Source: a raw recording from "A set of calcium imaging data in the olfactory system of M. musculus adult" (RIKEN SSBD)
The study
Two-photon GCaMP imaging in living adult mice at several levels of the olfactory system, comparing activity during nasal airflow and during odors at several dilutions.

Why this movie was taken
It is one trial of a concentration series that also includes other butyric acid dilutions, 'Hex' (hexanoic acid or hexanal) and no-odor blanks. The mouse is tracheotomized, with artificial sniffing at one cycle per 0.6 s (inferred). GCaMP3 reports calcium in mitral/tufted cells of the olfactory bulb, probably their dendrites in glomeruli (inferred). Odor: butyric acid 1:8100, read from the file label. Stimulus times were not recorded; onset near 55 s is inferred from signal timing in sampled trials of the series. Both panels show the same 509 x 24 µm strip, 0.66 µm per pixel. Top: fluorescence, fixed contrast, lightly smoothed. Bottom: dF/F against the mean of 48-53 s, blurred by 4 µm: black no change, red +30%, yellow +80%, white +150% or more, blue -25%, cyan -50%. Each of 207 frames averages 3 scans, 0.106 s apart, covering 48.0 to 69.8 s of a 73 s recording. Motion and bleaching are not corrected and detector offset is not subtracted.

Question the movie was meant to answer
Does calcium fluorescence in this strip change during the butyric acid trial, and if so where, when and in which direction, and does it follow the sniff cycle?

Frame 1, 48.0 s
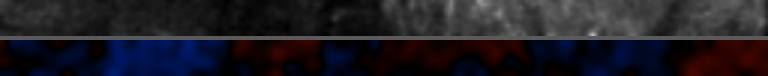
Mitral and tufted cells, the output neurons of the olfactory bulb, are at baseline here, about 7 s before the inferred odor onset. Each normally sends an apical dendrite into one glomerulus, where axons of sensory neurons sharing one odorant receptor release glutamate onto its tuft. Depolarization and spiking bring calcium into the dendrite, and GCaMP3 brightens, lagging and smoothing the electrical activity. Periglomerular and other interneurons inhibit these tufts, so an odor can lower calcium as well as raise it. In other work, airflow alone can drive sensory neurons, some of which are mechanosensitive, so sniffing may pace the glomeruli before any odor arrives. The trial asks whether dilute butyric acid adds to or suppresses that activity.

Resting fluorescence is uneven: about half the strip is bright, finely textured neuropil, probably dendritic tufts, and the rest is dim, with less indicator or sparser processes in focus. Calcium signal is already not uniform, since a dim stretch roughly 75 µm wide, about glomerulus-sized, sits modestly below its own baseline mean while other patches sit slightly above. These could be glomeruli at different phases of the sniff cycle, but noise or slight motion could do the same, and one frame cannot separate them.

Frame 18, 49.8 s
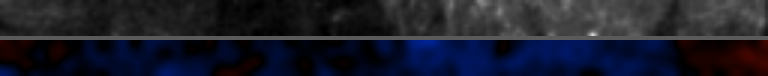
Before any odor, mitral and tufted cell dendrites appear to be driven by the airflow itself. Across the broad bright neuropil, GCaMP3 rises modestly above baseline near 48.3, 48.8 and 49.5 s and falls to or below it between, ending below baseline now. That spacing fits the inferred 0.6 s sniff, probably because each pulse of air excites sensory axons and the calcium partly clears before the next. The rises vary in size, and there is no sustained trend.

The neuropil across a narrow dim gap, probably a border between glomeruli, does the opposite: it dips when its neighbour rises, and is above baseline now. Its glomerulus may be driven later in the cycle, or inhibited by periglomerular cells. Tissue movement locked to airflow could add to the swings, but structures hold their positions and the sign flips at this border, favouring real calcium differences. The dim stretch noted earlier mostly swings with the bright neuropil, so its initial dip was probably a phase of the cycle.

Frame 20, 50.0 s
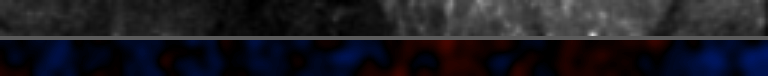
The broad bright dendritic neuropil enters its next airflow-paced rise: GCaMP3 goes from about -6 to -7% at 49.8 s, to almost baseline at 49.9 s, to modestly and patchily above it at 50.0 s. That is about 0.5 s after the previous rise, close to one sniff given the sampling, so mitral and tufted tufts are probably receiving another pulse of sensory input, still without odor.

The neuropil beyond the dim border moves oppositely over the same 0.2 s, from about +4% to -5%, which again suggests a glomerulus with a later drive or phasic inhibition. The fall is quick for GCaMP3, but the whole territory dims together while its texture stays in place, so sideways movement is an unlikely cause; a slight axial focal shift cannot be ruled out. In the dimmer half, the stretch about 75 µm wide reaches its trough at 49.9 s and has only just turned upward by 50.0 s, so it follows the bright neuropil by roughly 0.1 s in this cycle, while the outer end stays slightly below baseline.

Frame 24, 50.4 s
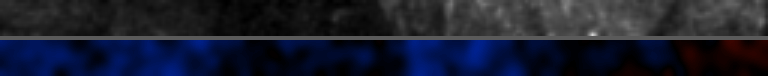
The bright mitral/tufted neuropil finishes one airflow-paced cycle and enters the trough. GCaMP3 peaks modestly at 50.1 s, about 0.6 s after the 49.5 s rise and so one inferred sniff, then passes baseline at 50.2 s and is below it by 50.3 s. Sensory drive has probably paused while calcium is cleared. Falling below baseline need not mean inhibition, because the baseline averages over peaks and troughs.

By 50.4 s the dip is deepest in the bright neuropil nearest the dim half, near -8%, while the rest is near baseline, perhaps because these are separate glomeruli. The dim half shows weak, patchy rises at 50.1–50.2 s, then falls broadly to about -8%, so it follows this cycle. The neuropil past the border again runs opposite, above baseline from 50.3 s. Its swings are only a few percent either side of the mean, so GCaMP3 does not have to empty within a sniff to produce them, and the tissue shows almost no sideways displacement in time with them. Drive in the opposite half of the sniff cycle is therefore the better explanation, with an axial focal shift still possible.

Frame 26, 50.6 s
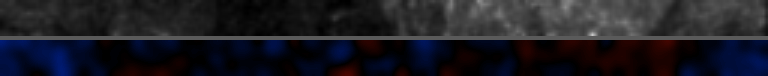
The mitral/tufted tufts begin another airflow-paced rise, 0.4–0.5 s after the 50.1 s peak and still well before the inferred odor onset. The rise is staggered. The bright neuropil next to the narrow border leads, with GCaMP3 modestly above baseline at 50.5 s and still raised at 50.6 s, while the part nearer the dim half only climbs out of its deeper trough to around baseline. This repeats the split seen at 50.4 s and supports two glomeruli driven at slightly different latencies.

The neuropil past the border again moves oppositely, from just above baseline at 50.4 s to slightly below at 50.5 s and a little further below at 50.6 s. The change is about 6%, small enough for ordinary calcium clearance between inputs and close to the frame-to-frame noise, so it says nothing by itself about movement. The dim half recovers patchily: its 75 µm stretch is back at baseline by 50.6 s, but its outer end stays low, so that end follows this rise weakly or late.

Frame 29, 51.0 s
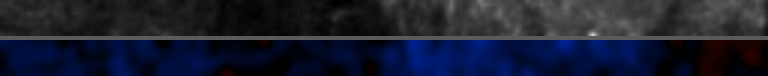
The mitral/tufted tufts drop into another trough, about 0.6 s after the one at 50.3–50.4 s, so the cycle again matches one inferred sniff, with no odor needed. GCaMP3 in the bright neuropil slips to or just below baseline by 50.8 s and is broadly below it by 51.0 s, deepest again nearest the dim half at about -9%. Sensory drive has probably paused while calcium clears. That part never rose clearly above baseline this cycle, so its drive was weak here as well as later than that of the neuropil next to the border.

In the dim half, part of the 75 µm stretch rises slightly at 50.8 s, about 0.6 s after its rise at 50.1–50.2 s, fades by 50.9 s and is below baseline at 51.0 s. It is small, but its timing fits the same airflow rhythm, so it is probably this territory's next sniff response rather than noise. The neuropil past the border again opposes its neighbour, turning from below to above baseline over about 0.2 s, as expected if its drive falls in the other half of the cycle.

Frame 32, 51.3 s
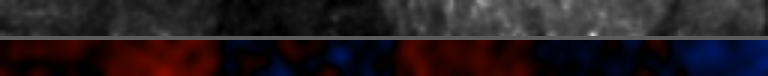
Two groups of mitral/tufted dendrites now rise steeply together, still before the inferred odor onset, so the airflow probably drives them. GCaMP3 in the bright neuropil nearest the dim half stays low through 51.1 s, near -11%, starts recovering at 51.2 s and is at about +6% at 51.3 s. The 75 µm patch in the dim half rises slightly more, to about +9%, starting faintly at 51.2 s. Both rises stop near visible edges in the neuropil, while the darkest stretch between them stays mixed and the bright neuropil next to the border only reaches about baseline. That pattern suggests separate glomeruli sharing a sniff phase.

The rise comes 1.2 s after the 50.1 s peak, or two inferred sniffs. The part nearest the dim half rises further than the part next to the border this time, though not earlier, so the strength of airflow drive probably varies between cycles in each glomerulus. The neuropil past the border again runs opposite, falling below baseline by 51.2 s, which fits a glomerulus driven in the other half of the sniff.

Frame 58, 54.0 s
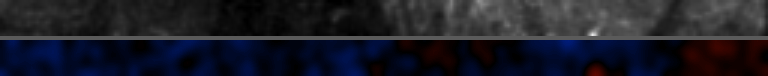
The mitral/tufted tufts are paced by the airflow throughout this interval, rising once every 0.6 s without a sustained increase, as expected before the inferred odor onset. GCaMP3 in the 75 µm patch peaks at 51.4, 51.9, 52.6, 53.2 and 53.7 s, usually +6 to +12%, and the bright neuropil nearest the dim half peaks close to the same times, but by only about +3% at 51.9 and 52.6 s and by +13% at 53.8 s. These glomeruli therefore share a sniff phase while the strength of each response varies independently. The bright neuropil next to the border peaks slightly earlier than both.

The neuropil past the border keeps the same rhythm about half a cycle later, peaking at 51.5, 52.1, 52.8, 53.3 and 53.9 s, so its opposition to its neighbour is steady.

A thin curved process in the darkest stretch, perhaps a neurite, brightens along its length from about 52.0 s, reaches roughly +15% near 52.5 s and fades by 53.2 s. It spans two sniffs and its neighbours hardly shift sideways, so a slow calcium event is plausible, though a small axial focal change could do the same.

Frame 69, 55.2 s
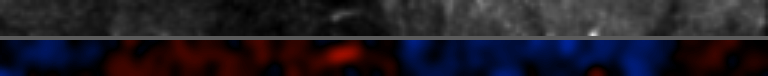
The patch about 75 µm wide in the dim half follows two airflow-paced cycles up to the inferred odor onset. GCaMP3 there climbs from below baseline at 54.0 s to above it at 54.2–54.5 s, returns to about baseline at 54.6 s, peaks at 55.0 s and is weakening by 55.2 s. The rises stop at its visible edges, supporting one glomerulus whose tufts share sensory drive. The bright neuropil joins these rises only weakly and is broadly below baseline at 55.2 s, while the neuropil past the border is again opposite, slightly above.

The curved process in the darkest stretch brightens from about 54.5 s and remains bright at 55.2 s, outlasting the patch's intervening trough, so it is not simply following each sniff. It may be accumulating calcium, but the dim band along one side at 54.6 s suggests it also shifted or came into focus. Because it began brightening before 55 s, and the patch's larger peak may be ordinary variation, no odor response is yet established.

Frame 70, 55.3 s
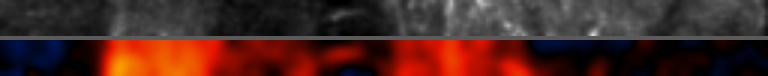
Two groups of mitral/tufted dendrites are now strongly recruited, and this is probably the first response to butyric acid. In about 0.1 s GCaMP3 in the roughly 75 µm patch of the dim half goes from near baseline to about +45%, and the bright neuropil nearest the dim half goes from below baseline to about +25%, more along its brightest strands. Both exceed the airflow-paced swings described so far. The patch also brightens visibly in the fluorescence itself and keeps a sharp edge, so a focal shift is an unlikely sole cause.

The outer dim end and the neuropil on both sides of the border stay near or slightly below baseline, which favours odor-selective input to particular glomeruli. The same two territories rose together at 51.3 s, so the odor probably adds to drive at a shared sniff phase. The dim tissue between them rises only modestly, to about +15% beside the patch. The curved process holds the raised level it had already reached, near +15%, without a step of its own, so it has not yet clearly joined this response. Whether this rise repeats or outlasts one sniff is still open.

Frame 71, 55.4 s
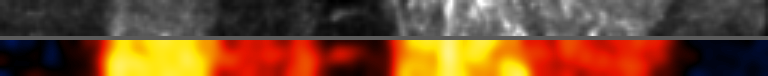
The odor-driven wave, if that is what this is, is still building and has recruited a further group of mitral/tufted dendrites less than 0.1 s after the first two. GCaMP3 doubles its rise in the 75 µm patch, to about +85%, and triples it in the bright neuropil nearest the dim half, to about +77%. The bright neuropil next to the border jumps from baseline to about +30%, so my 55.3 s reading of it as unresponsive was premature. It is probably a glomerulus with weaker or slightly slower sensory input.

The rise stops at the border: neuropil beyond it and the outer dim end stay near or slightly below baseline, so recruitment remains selective. The dim tissue beside the patch reaches about +30% up to an edge of its own, perhaps another weakly driven glomerulus, although scattered light from its neighbour could contribute. The fluorescence brightens while keeping its texture, so calcium entry explains this better than movement.

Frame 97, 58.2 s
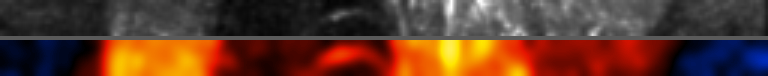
The butyric acid response, if that is what it is, outlasts single sniffs and is rebuilt by each one. The strongly driven mitral/tufted dendrites peak at about 55.5, 56.1, 56.7, 57.2–57.3 and 57.9 s, once per 0.6 s sniff, and never return to baseline between, probably because each sniff adds calcium before the last has cleared. GCaMP3 in the 75 µm patch is highest at 56.1 s, about +120%, with later peaks sinking to +98%; the bright neuropil nearest the dim half also peaks at 56.1 s, above +130% and locally beyond +150%. Each falls by roughly 30–40 points between sniffs, so the low at 58.2 s, near +58% in both, is a sniff trough. The neuropil next to the border peaks near +64% and falls to +20–30% in its troughs.

The dim tissue beside the patch reaches +60% at 55.7 s but only +15% by 57.2 s, while the patch stays high, so scattered light cannot explain it. Adaptation or inhibition may cut it short. The curved process climbs more slowly, to about +55% at 56.3 s, and remains raised, so it too joins the response.

Past the border, the neuropil gives one last airflow-paced rise at 56.4 s, then sinks from 57.0 s to about -9% and stops oscillating, probably through lost sensory drive or inhibition.

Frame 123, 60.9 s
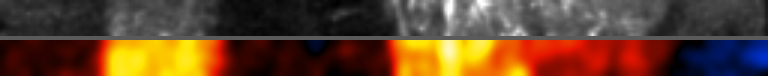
The odor-driven mitral/tufted tufts hold a raised calcium level and are driven again by every sniff. GCaMP3 in the 75 µm patch peaks at 58.5, 59.0, 59.7, 60.3 and 60.8 s, 0.6 s apart, declining only from about +92% to +82% and dropping to +50–58% between; the bright neuropil nearest the dim half does the same, its peaks sinking from +93% to +74%. The neuropil next to the border follows with smaller swings, +10% to +30%. These swings are three to four times the pre-odor ones in the strongly driven territories, so odor adds to airflow drive. Their timing has moved too: the patch now peaks about 70 ms before the neuropil next to the border, where without odor it trailed by about 75 ms, and the bright neuropil follows the patch by about 40 ms. Stronger sensory input probably brings tufts to threshold earlier in the sniff.

The curved process fades from about +30% to below +10% despite sustained glomerular activity; adaptation, inhibition or a focal shift could explain this. Past the border, the neuropil stays flat near -8 to -11%, with almost no sniff rhythm. Airflow goes on, so its earlier swings were probably activity rather than tissue movement, and that activity is now suppressed.

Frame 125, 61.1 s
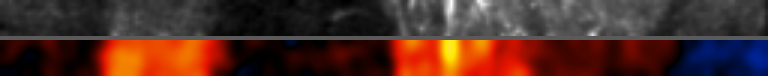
The odor-driven mitral/tufted tufts are between sniff-driven inputs, with calcium clearing faster than it enters. GCaMP3 falls in both frames and in all the driven territories together, from the peaks near 60.8 s: the 75 µm patch goes from about +75% to +45%, the bright neuropil nearest the dim half from about +70% to +42% apart from a focus still near +70–80%, and the neuropil next to the border from about +23% to +9%. The fall repeats those in each of the previous sniffs, so it is the normal trough rather than the end of the response.

Losing about 40% in 0.2 s also happened in earlier troughs, so GCaMP3 can follow this sniff drive, though a steeper fall next to the border leaves room for inhibition. The patch is a little ahead of the bright neuropil on the way down, which keeps the small difference in sniff phase seen through the response. Past the border, the neuropil stays about 8–10% below baseline and does not rise as its neighbour falls, so it no longer mirrors each cycle.

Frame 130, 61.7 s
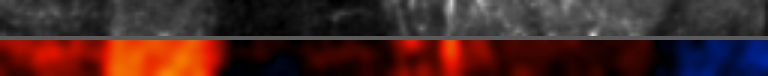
The 75 µm patch gives one more sniff-paced rise, adding sensory input to its mitral/tufted tufts on top of the raised calcium. Its GCaMP3 signal bottoms at 61.2 s near +42%, climbs to about +72% at 61.5 s, roughly 0.6 s after its last peak, and is falling through +45% at 61.7 s.

The bright neuropil nearest the dim half barely responds to this sniff, pausing near +30% at 61.3–61.5 s and ending near +15%, with its focus down to about +30%. Its drive is probably weakening through adaptation or inhibition, or the odor is waning. The part next to the border rises only slightly.

The outer dim end, which had barely responded, climbs from about baseline at 61.2 s to roughly +20%, locally near +30%, at 61.6 s, about 0.1 s after the patch peaks. It trailed the patch in its airflow rhythm before odor as well, which suggests a later-driven glomerulus. A smaller rise occurs there at the same moment in a no-odor trial, so a change in airflow as a valve switches may drive part of it. Past the border, the neuropil stays near -10% without an opposing swing.

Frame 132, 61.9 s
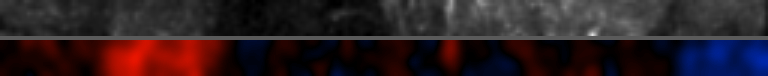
The odor-driven mitral/tufted tufts keep losing calcium, and the fall now runs past an ordinary sniff trough into the decline of the response. GCaMP3 in the 75 µm patch slides from about +45% to +30%, then +20%, well below its +42% low at 61.2 s and below every trough since the response began.

The bright neuropil nearest the dim half and the part next to the border reach a patchy baseline, with only the focus still slightly raised, near +10%. The outer dim end loses most of its brief rise, from about +20% to +4%. The patch thus outlasts its neighbours, perhaps through stronger input or less inhibition. Odor offset is the simplest cause of the joint fall; adaptation or an unusually deep trough remain possible until the next sniff.

Past the border, the neuropil stays near -9 to -10%, still without a sniff rhythm; whatever suppresses it has not yet lifted as its neighbours quieten.

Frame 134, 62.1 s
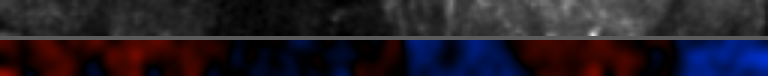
The butyric acid response is close to over in its last holdout, the 75 µm patch, whose mitral/tufted tufts keep clearing calcium. GCaMP3 there falls from about +20% to +13% and then to a patchy +7%, about 0.6 s after its last peak. This sniff brings no rise in the patch although the neuropil next to the border does respond on schedule, edging up to about +5% at 62.1 s, roughly 0.6 s after its previous peak. The airflow therefore continues, and waning odor or adapted sensory input explains the patch's silence better than a missed sniff.

The bright neuropil nearest the dim half drops below baseline, to about -6% and locally -10%, and its focus fades with it. It is falling while its neighbour across their shared edge rises, so it has not simply returned to its airflow rhythm. Inhibition outlasting the odor, or reduced sensory release after strong drive, could cause this.

Past the border, the neuropil stays suppressed near -10 to -12% even as the response ends, so brief inhibition tied to its neighbours' activity explains it poorly.

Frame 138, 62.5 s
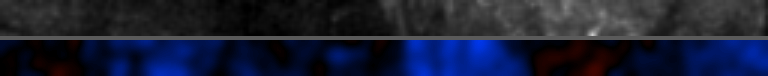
The butyric acid response is now over in all the main driven territories, and some mitral/tufted tufts fall below their pre-odor calcium level. The 75 µm patch sinks from about +7% at 62.1 s through baseline to roughly -9% by 62.4–62.5 s. The bright neuropil nearest the dim half keeps deepening to about -14%, locally near -20%, with no airflow-paced rise in over 0.4 s. Lingering inhibition, or weakened sensory release after strong drive, probably contributes, since a drop confined to the strongly driven territories is not what bleaching would give.

The outer dim end instead stays near +8% until 62.3 s, sharply bounded from the already depressed patch, then fades to about baseline. This is its second brief rise in about 0.7 s, close to one sniff, again trailing the patch's place in the cycle, which supports a separate, later-driven glomerulus. The part next to the border dips slightly at 62.3–62.4 s and patchily recovers by 62.5 s, half a sniff after its 62.1 s rise and so still following the airflow. Past the border, the neuropil remains near -10%.

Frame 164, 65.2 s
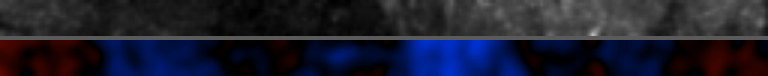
The most strongly odor-driven mitral/tufted tufts remain below their pre-odor calcium level for 2.7 s, more than four inferred sniffs, and have also lost much of their airflow rhythm. GCaMP3 stays near -15%, locally -20%, in the bright neuropil nearest the dim half, where sniff swings shrink from about 5% before odor to 1%, and around -5 to -12% in the 75 µm patch, where they fall to about 2%. Meanwhile the less driven part next to the border keeps its full rhythm, peaking at 62.7, 63.3, 63.8, 64.5 and 65.1 s. Airflow is therefore reaching the nose, and what is missing is the response to it. That favours weakened sensory release, lingering inhibition or lower excitability over bleaching. In other work, odor responses stay reduced for a minute or more after prolonged odor, largely through reduced sensory input (PMC4585128).

Past the border, the neuropil stays near -10% until 63.4 s, then recovers in steps, its sniff peaks climbing from -6% at 63.5 s to +4% at 64.7 s. Its rhythm returns with its level, which fits slowly lifting suppression rather than drift. The outer dim end again peaks slightly at 64.6 and 65.2 s, paced by the airflow.

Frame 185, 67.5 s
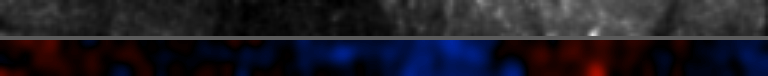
The mitral/tufted tufts are recovering from the post-odor depression at different rates. GCaMP3 in the 75 µm patch rises from about -8% at 65.4 s to around baseline from 66.3 s. The more strongly depressed bright neuropil nearest the dim half eases only from about -13% to -7 to -12%, still low 5 s after the response ended, though small airflow-paced rises are reappearing at 65.7, 66.3 and 66.9 s. Unequal recovery fits inhibition or weakened sensory release that scales with prior drive. A compact bright spot beside the border stays raised while its surroundings fluctuate, so a small local focal change may contribute there.

The outer dim end follows the airflow with growing rises, about +7% at 65.8 s and +12% at 66.4 and 67.0 s, one per sniff, without matching growth in its neighbours.

The neuropil on either side of the border again alternates in every sniff: the part past it peaks at 65.9, 66.5 and 67.2 s and the part before it at 65.6, 66.2, 66.9 and 67.4 s. The suppressed territory has thus recovered both its baseline and its old half-cycle delay, as expected if its airflow drive has been restored.

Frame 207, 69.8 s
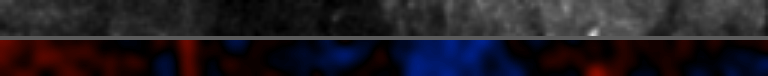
By the end, the mitral/tufted tufts nearest the dim half are still depressed, while territories that were weakly driven or suppressed by the odor are the most active. GCaMP3 in the bright neuropil nearest the dim half stays near -7 to -12%, more than 7 s after its response ended, with sniff swings of about 2%, half their pre-odor size. That favours lasting loss of sensory release or excitability over brief inhibition, and in a no-odor trial this neuropil keeps its rhythm and shows no such lasting drop, which argues against bleaching. The 75 µm patch hovers within about 5% of baseline, but its sniff rhythm remains weak, so its recovery is incomplete.

The outer dim end rises at 67.6, 68.2, 68.8 and 69.4 s, once per sniff, to about +15% and locally above +20%, so it is clearly airflow-paced and stronger than before odor. Its resting level also drifts between trials, downward in the no-odor one, so this late strengthening need not be caused by the odor. Past the border, the neuropil peaks at 67.7, 68.4, 68.9 and 69.5 s, reaching +15%, and still alternates with its neighbour, so its airflow drive has fully returned.

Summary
Mitral and tufted cells gather sensory input in glomeruli, where interneurons can restrain them; GCaMP3 reports the resulting calcium with a lag. From 48 to 55 s their probable dendrites rise and fall by about 5% every 0.6 s, paced by airflow. Each territory keeps its own place in the cycle: the patch and the bright neuropil nearest the dim half peak about 70 ms after the neuropil next to the border, the outer dim end about 120 ms after it, and the neuropil past the border half a cycle away.

At 55.3–55.4 s, near the inferred odor onset, three territories are recruited within about 0.1 s. The 75 µm patch reaches about +120% and the bright neuropil more than +130% at 56.1 s; the neuropil next to the border reaches +64%, and the dim tissue beside the patch responds only briefly. Every sniff then drives a new peak until about 61 s, on raised calcium that slowly declines. By 61.9 s mainly the patch remains active, and by 62.5 s the response is over.

The strongest responders then fall below baseline and lose much of their airflow rhythm. The patch returns near baseline from 66.3 s, but the bright neuropil is still at -7 to -12% at 69.8 s.

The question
Answered for this strip. Fluorescence rises in selected territories at 55.3–55.4 s, stays up for about 6 s and then falls below baseline. The neuropil past the border instead sinks to about -10% from 57 to 63.5 s and recovers by 64.7 s. A no-odor trial of the same strip shows neither the rise nor the two depressions, a 1:2700 butyric acid trial repeats all three, and two 'Hex' trials do not recruit the patch or the bright neuropil. Butyric acid is therefore the likely cause, though stimulus times were not recorded.

Calcium follows the sniff cycle before, during and after odor. In the strongly driven territories the swing grows from about 5% to 17–18% either side of the mean. Sideways tissue movement at this rhythm is under about 0.1 µm within each territory, and the rhythm disappears past the border while it continues elsewhere, so movement is not its main cause; small axial shifts cannot be excluded.

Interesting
1. Odor changes timing as well as size. The patch trails the neuropil next to the border by about 75 ms without odor and leads it by about 70 ms during odor, and the 1:2700 trial repeats this. Stronger input may bring tufts to threshold earlier in the sniff. I am fairly sure of the shift, less of its cause, because GCaMP3 may distort timing at high calcium. Use a faster indicator, record airflow and vary concentration.

2. Past the border, odor silences the airflow response itself. The 'Hex' trials suppress this neuropil equally without recruiting the patch or the bright neuropil, so inhibition from those neighbours is not required. In other work, suppressed mitral/tufted calcium was nearly always matched by reduced glutamate input (PMC8059884). I am confident of the suppression, not of its origin. Image glutamate release there, then silence local interneurons.

3. After odor, the bright neuropil stays depressed for over 7 s with its airflow swings cut from 5% to 1–2%. Weakened sensory release, inhibition or lower excitability could do this. Image sensory axon terminals, and block GABA-B receptors. The outer dim end's rise at 61.6 s is less special than it looks: it recurs in all the odor trials compared and, smaller, without odor, so a valve or airflow change probably contributes.

